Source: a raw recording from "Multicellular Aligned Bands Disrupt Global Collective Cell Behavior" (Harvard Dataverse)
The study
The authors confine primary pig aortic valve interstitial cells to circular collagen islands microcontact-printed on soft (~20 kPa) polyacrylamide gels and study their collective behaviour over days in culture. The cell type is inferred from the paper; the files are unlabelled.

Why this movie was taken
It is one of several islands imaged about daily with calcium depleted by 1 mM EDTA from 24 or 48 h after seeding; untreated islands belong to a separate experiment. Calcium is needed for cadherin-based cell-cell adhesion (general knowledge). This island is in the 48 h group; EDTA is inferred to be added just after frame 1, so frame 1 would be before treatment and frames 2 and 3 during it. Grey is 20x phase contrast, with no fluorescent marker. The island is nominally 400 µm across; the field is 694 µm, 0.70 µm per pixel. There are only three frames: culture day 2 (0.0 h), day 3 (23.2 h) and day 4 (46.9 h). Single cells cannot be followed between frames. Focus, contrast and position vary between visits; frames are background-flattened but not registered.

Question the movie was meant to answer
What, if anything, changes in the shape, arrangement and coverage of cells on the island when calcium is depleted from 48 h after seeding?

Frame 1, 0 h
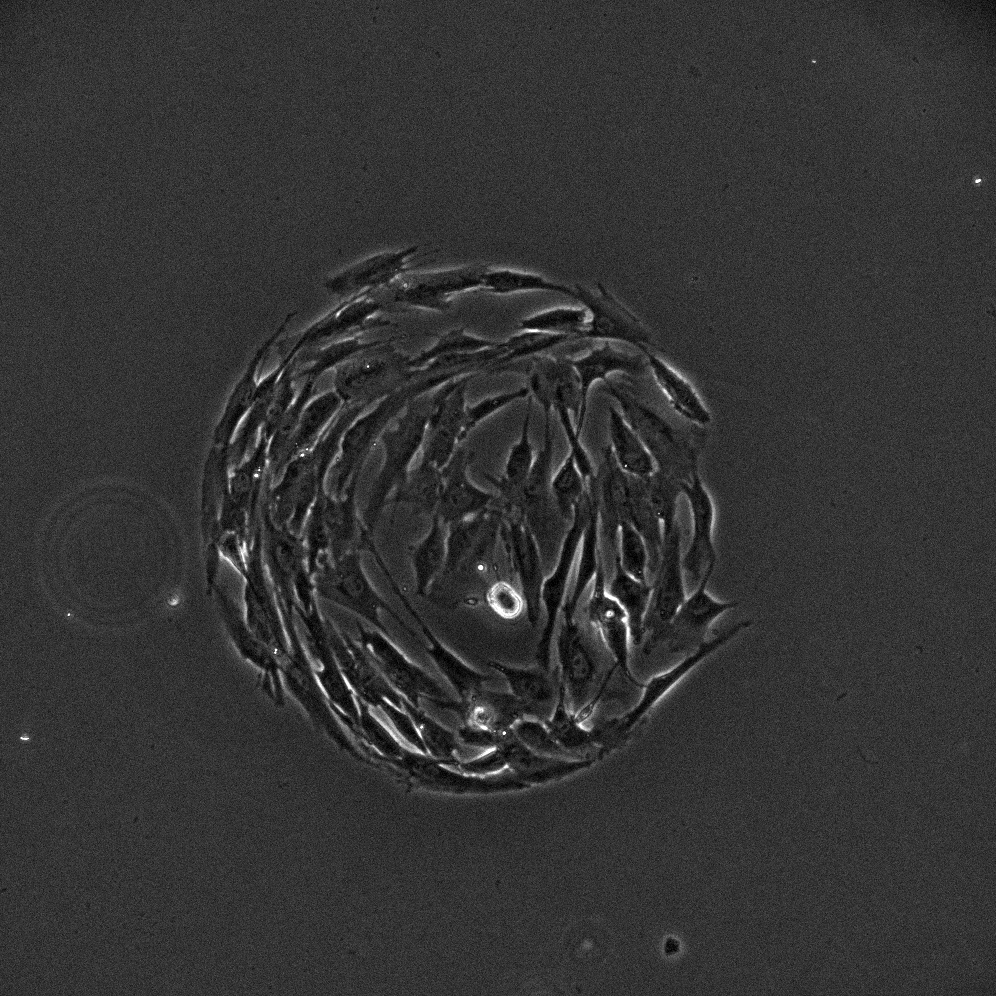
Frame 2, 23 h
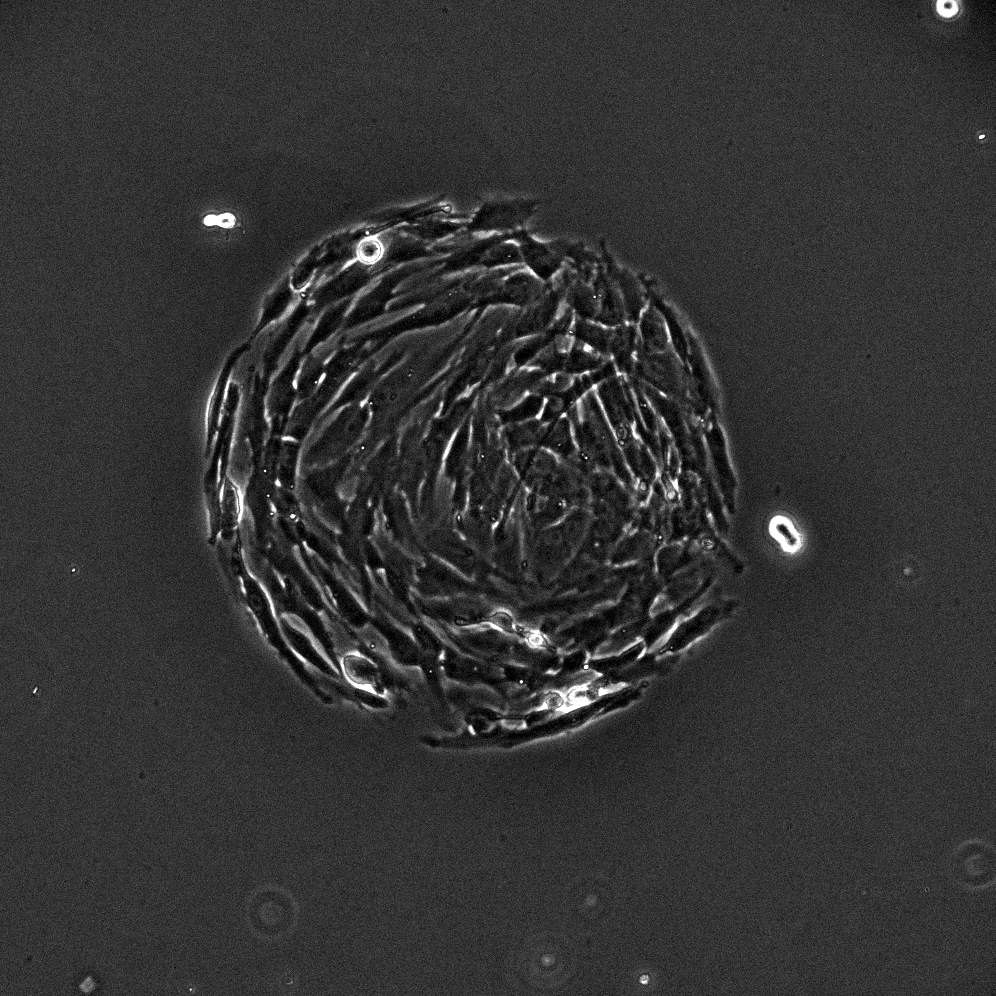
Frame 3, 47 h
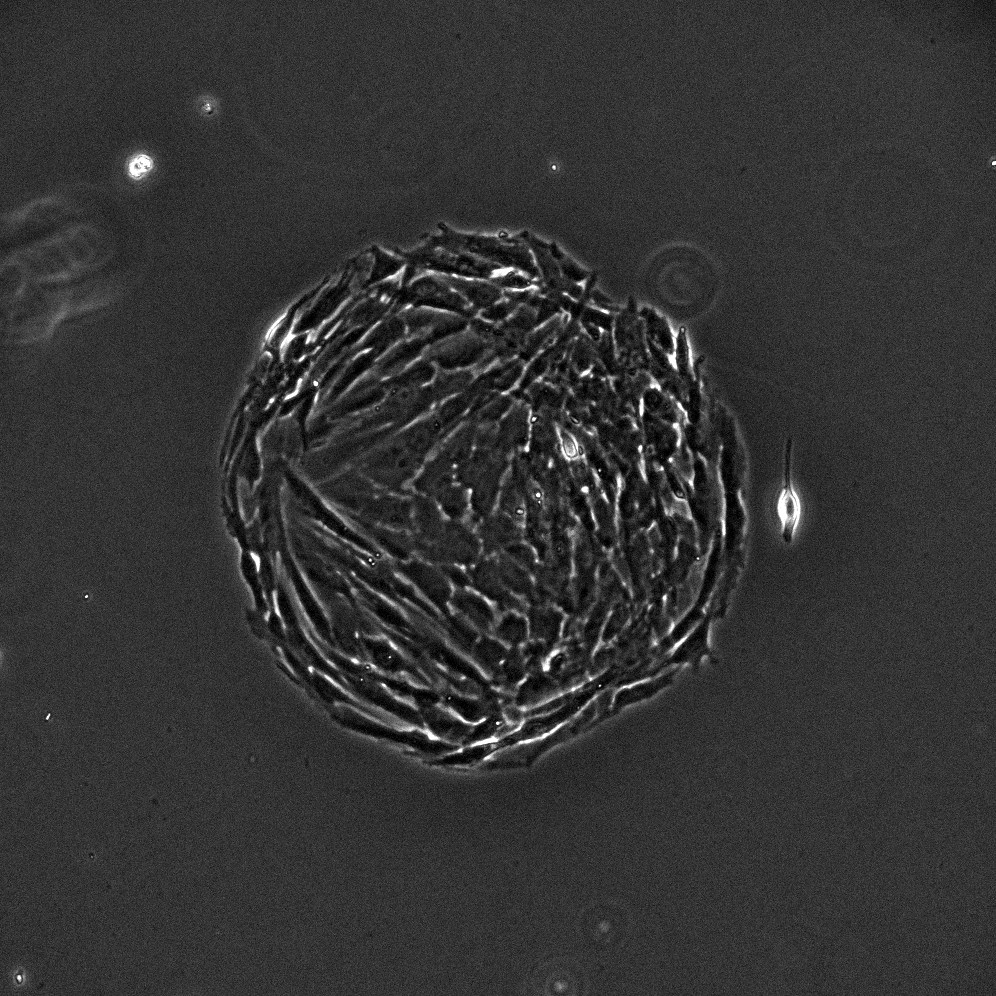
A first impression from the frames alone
Circular cell order becomes a triangle of chord-like bundles with three comet-like defects. At 47 h, three comet-like orientation defects sit at similar depths inside the rim, by eye roughly 0.8 of the island radius. Chord-like cell arrays join them around a less ordered centre. The right-hand side of the triangle was foreshadowed at 0 h by straight cells running between the upper and lower foci; the two left-hand sides appear between 23 and 47 h. Established theory: a nematic aligned with a disc edge needs a total charge of +1, usually met by two +1/2 defects. An extra +1/2 and -1/2 pair costs elastic energy and should tend to annihilate in a passive material. Inference: active stress, pinning or matrix memory may have created or stabilised the triangle. Single daily frames cannot show whether it lasts.

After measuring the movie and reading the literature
One cell island shows a third comet-like defect
In one of six round islands of heart-valve cells, and in one of 18 frames, the cells' alignment showed three comet-shaped faults plus one compensating three-armed fault instead of the usual two comets; what caused it and whether it lasts are untested.

What could not be tested comes first. No untreated island, later frame, hourly series, matrix image or traction map was available. The cause, the lifetime and any effect of calcium removal are therefore open.

Spindle-shaped cells on a round island line up with its edge, so their alignment must carry a total charge of +1, usually as two comet-like +1/2 defects (established theory). At 47 h this island has three comets and one three-armed -1/2 defect. That is 1 of 6 islands and 1 of 18 frames.

The measurement is firm within limits. The wide pair is present in 28 of 28 settings, though 8 of them add a further short pair; short pairs at 0 h and 23 h vanish on smoothing. Counts in synthetic fields were right in 24 of 24 moderate-noise trials and 0 of 24 at very high noise, where false wide pairs arise. Order is lowest in the island's centre. Averaging, or two overlapping layers projected into one image, could therefore distort the field, most of all at the upper right and centre; the left comet is well ordered. The comets lie at 0.60-0.69 of the radius, not 0.8.

The right side of the triangle is the old two-comet pattern from 0 h. The left-flank pair is new: cells there ran along the rim at 23 h. If the frames show the same island, the pair was made in culture.

It did not repeat in five other treated islands (0 of 15 frames). One of those, before EDTA and with gaps, kept a narrower pair, and others showed wide pairs at some scales only. Many were less covered, so this is not a fair density match.

Would passive elasticity hold it? In a simple model the left comet is pulled toward its partner, and the pair closes about seven times sooner than the 0 h state relaxes. The model is not calibrated in hours, and the cost of the pair depends on a core energy I did not measure. The nearest paper opened, PMC8767198, computes the same annihilation and says experiments had found only two comets in discs. What remains new is a single still of cells in the four-defect state. Island shape is an unlikely cause.

That something beyond passive elasticity opened the pair is a reasonable inference. That it is stabilised is unsupported, since it is seen only in the last frame. The new comet's tail points at its partner, and contractile comets move tailward, so it may already have been closing.

The source record does not mention defects, but the paper could not be read. The deciding test is hourly imaging of treated and untreated islands at equal density.

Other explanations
1. Transient fluctuation caught by chance (about 50% as regards lifetime; overlaps the best explanation). For: 1 of 18 frames. Against: the only wide pair that survives all scales.
2. Matrix or adhesion pinning as a contributor (25%). For: matrix holds defects in myoblast sheets. Against: no matrix image here; explains holding, not birth.
3. Overlapping layers read as one field (15%). For: dense textured zone at upper right, low central order. Against: loops of 0.15-0.30R round the left comet have mean S 0.45-0.55.
4. EDTA effect (10%). For: appears during treatment. Against: 0 of 5 other treated islands repeats it; coverage rises too (bare-like area 2.8% to 0.2%).
5. Measurement artefact of smoothing or low order (10%). For: false wide pairs at very high noise. Against: 28 of 28 settings, loop tests, moderate-noise controls.
6. Island shape (5%). Three-lobed domains of amplitude 0.3 can hold four defects; here the amplitude is 0.037, with lobes (3, 123, 243 deg) between the comets.
7. A frame from another island: unlikely, not excluded, as frames are not registered.

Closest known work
Nearest: PMC8767198 (opened). Same: spindle cells in a disc with tangential edge, a computed four-defect case in which a +1/2 and a -1/2 annihilate, leaving two +1/2. It states that Duclos et al. found experimentally only two +1/2 defects in discs. Differs: theory without activity. What is left as new: one still image of cells in the four-defect state, with its measured positions.
Duclos et al. 2017, Nat Phys (not opened; known only through that citation): two-defect baseline.
PMC13594122 (opened): contractile myoblasts, +1/2 moving tailward, matrix-stabilised defects; no circular confinement in the passages read.
PMC10019763 (opened): stationary +1/2 defects in myoblast sheets, linked to matrix; boundary-free sheets.
PMC9637202 (opened): microtubule active nematic in discs, total charge +1, pairs made by bend instability at the wall; there the -1/2 stays at the wall, the reverse of this island.

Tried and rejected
Counting foci by eye: comet-like foci are also visible in EDTA24h_A1_ROI12 and ROI17, but smoothing reduces their days 2-3 to two +1/2. A first robustness script gave no output and was redone. A symmetric three-plus-one passive equilibrium: the radius search stopped at its lower limit (0.3R), so no equilibrium was found; the Hessian there has strongly negative modes. Island shape as cause. My earlier wording that the pair was wider than in all 17 other frames was wrong: some show wider pairs at single or few scales, and only survival across all scales sets this frame apart.

